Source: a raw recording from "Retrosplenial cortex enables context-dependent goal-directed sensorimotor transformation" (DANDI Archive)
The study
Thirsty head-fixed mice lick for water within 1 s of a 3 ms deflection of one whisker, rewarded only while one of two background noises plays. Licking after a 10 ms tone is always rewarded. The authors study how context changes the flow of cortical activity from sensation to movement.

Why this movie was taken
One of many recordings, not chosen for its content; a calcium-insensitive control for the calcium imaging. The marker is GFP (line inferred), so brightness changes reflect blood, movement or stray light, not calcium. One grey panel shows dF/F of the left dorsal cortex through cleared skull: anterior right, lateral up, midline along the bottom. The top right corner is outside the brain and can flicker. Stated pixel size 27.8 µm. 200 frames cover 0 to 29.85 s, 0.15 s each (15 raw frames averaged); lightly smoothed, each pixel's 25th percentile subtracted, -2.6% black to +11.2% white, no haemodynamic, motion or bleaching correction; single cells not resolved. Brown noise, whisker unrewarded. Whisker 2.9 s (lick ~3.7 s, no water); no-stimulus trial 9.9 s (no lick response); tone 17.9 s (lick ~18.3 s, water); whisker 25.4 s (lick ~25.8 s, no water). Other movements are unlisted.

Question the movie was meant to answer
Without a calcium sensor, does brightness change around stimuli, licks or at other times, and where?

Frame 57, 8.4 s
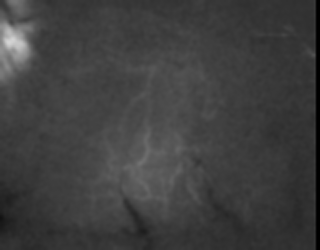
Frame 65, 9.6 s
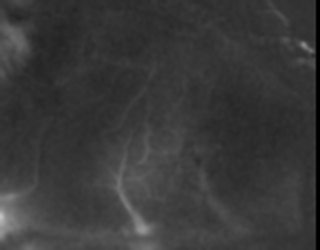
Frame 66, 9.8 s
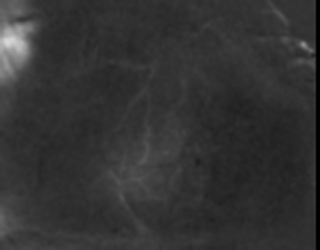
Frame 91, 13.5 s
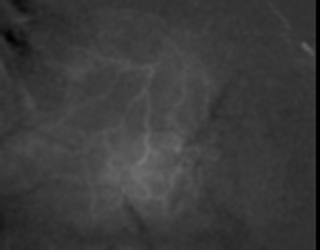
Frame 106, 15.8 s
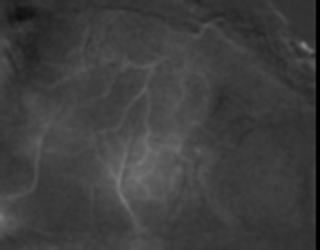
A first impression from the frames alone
A fixed point-like vascular structure goes faintly dark when veins look full and bright during the strongest body efforts. Seen in the frames: a compact round spot becomes bright at 18.8 to 19.5 s, fades by 20.4 s, and is bright again at 26.1 to 27.3 s. Thin lines seem to join it at 20.4 and 27.2 to 27.3 s. At about the same place a faint dark spot appears at 6.8 and 8.4 s, when the draining veins are also dark, and again near 24.4 s. I could not see it bright during the smaller venous surges at 3.6, 9.6 or 15.9 s. The earlier notes do not mention it. Inference: this could be a vessel seen end-on, such as an ascending vein, a bridging vein entering the dura or an emissary vein through the skull, that empties only above some pressure. If so, it is a local readout of strong effort and possibly a brain-to-dura or skull outflow point.

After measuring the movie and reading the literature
A tiny vein-linked spot brightens as mice move
In two recordings of one mouse, a small fixed spot over the back outer part of the cortex brightens together with the large veins near the midline, probably because a small vessel there briefly holds less blood, and it does so in graded fashion rather than only during the strongest efforts; what vessel it is remains untested.

The decisive tests could not be run: no raw-frame registration, baseline image, second wavelength, depth or pressure measurement was available. The spot's link to the veins is measured; its vessel type and cause are not.

In mouse PB193 a round spot over posterior-lateral cortex brightens by about 2% above its surround in the largest movement-linked episodes. It recurs at the same place in 1 of 1 other recordings of this mouse. In both, it follows the large vein entering the midline at r=0.95. Of 19 detected venous peaks, 11 come with a spot rise in the top 5% of 74 control sites; seven of the eight failures follow closely on an earlier peak, and one is a weak isolated surge. That explanation of the failures is post hoc.

GFP does not report activity, and blood absorbs its light, so brighter implies less blood. The veins are therefore emptier during effort, not "full" as the first title says, and the spot brightens with them. The first reader's most distinctive claim, silence in small surges, fails: the spot rises by 0.69% at 9.6 s and 0.52% at 15.9 s, above every control site. It is graded, with possible mild curvature at low levels.

Motion is the main rival. It explains 80% and 73% of the spot's variance, and the spot correlates 0.82 and 0.77 with a motion index. Yet the spot has no dark partner, has a positive integral, keeps a partial correlation of about 0.8, and still follows the vein at r=0.72 and 0.70 in the calmer half of frames. Those frames exclude the largest surges, so motion may inflate the peaks. Added stray light should brighten arteries too; they go the other way or do nothing.

Could processing produce it? The 25th-percentile subtraction is constant per pixel and cannot create a time course. Averaging 15 frames can blur a brief displacement into a blob, and that is not excluded for single frames, but it would not explain slow decays over seconds. Dividing by a dark baseline could enlarge the spot. The 30 s clips are excerpts, so how often it happens is unknown.

A thin line enters from the anteromedial side, which suits a vein seen end-on, but bridging, dural, emissary and skull veins are all possible. PB191 has an elongated counterpart, PB200 is equivocal and PB194 has none, so no claim is made beyond this mouse.

The searched parts of the source paper do not report it. The nearest paper opened, PMC11931294, already shows draining and meningeal veins losing haemoglobin during locomotion. What is left is one focal site seen through intact skull: a small new case of a known phenomenon.

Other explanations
1. Brain displacement or defocus over a dark object (about 16%). For: motion components explain 73-80% of the spot; spot-relief r 0.82 and 0.77. Against: no dark partner or ring, positive integral, stable centroid, partial r 0.77-0.82, r about 0.7 in low-motion frames. It probably adds to the peak size. Untested by true registration.
2. Stray light added over a dark vessel, or shadow from the patch (about 3%). Added light should brighten arteries too; they are uncorrelated or opposite. Patch r=-0.23 and -0.01.
3. Dust or hair on the skull (about 3%). A still speck cancels in dF/F, and this one has a line into it. The veins and spot moved by 0.5 and 1.1 px between recordings, which is too little to separate skull from tissue.
4. Artery or parenchyma (about 1%). Opposite time course at 20.4-22 and 28 s.
5. A vein that empties only above a pressure threshold (about 2%, the first reader's idea). Rejected as a hard threshold by clear responses to smaller surges; mild curvature remains possible.

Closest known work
NEAREST: PMC11931294 (Eyre 2025; opened, passages): locomotion evokes an early haemoglobin fall in large draining veins and meningeal veins. Same: veins, including meningeal ones, lose blood with movement. Differs: thinned window over somatosensory cortex, treadmill, several wavelengths; no punctate posterior-lateral site in the passages read. What is left as new: only the focal site through intact skull and its graded coupling to the midline veins.
PMC4181491 (Gao and Drew abstract; opened): most dural vessels constrict in locomotion (29 vessels, -11.2%) while pial vessels dilate. Differs: two-photon, single vessels. Its full paper, PMC4764666, could not be opened.
PMC12119086 (opened, passages): GFP brightness rises about 1% at locomotion onset, attributed mainly to blood occlusion, with vessel-shaped patterns. Same optical logic; no focal vein site in the passages read.
PMC10944460 (opened, passages): mouse sinus and skull-marrow connections at the rostral sinus; anatomy at another site.
Garborg 2025 bioRxiv on abdomen-driven brain motion: seen only as a citation, not opened.

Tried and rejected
Hard pressure threshold: rejected. Patch shadow and added light: rejected as drivers. Pure dipole motion: rejected by the profile; motion as a contributor is not rejected. The top PB200 site (48,92) correlates 0.84 but flips to black/white pairs, so it is not counted. The cross-mouse search was post hoc. The first script of a check crashed at PB194; a check supplied that case. Searches for lateral bridging or emissary veins in mouse returned mostly human anatomy.

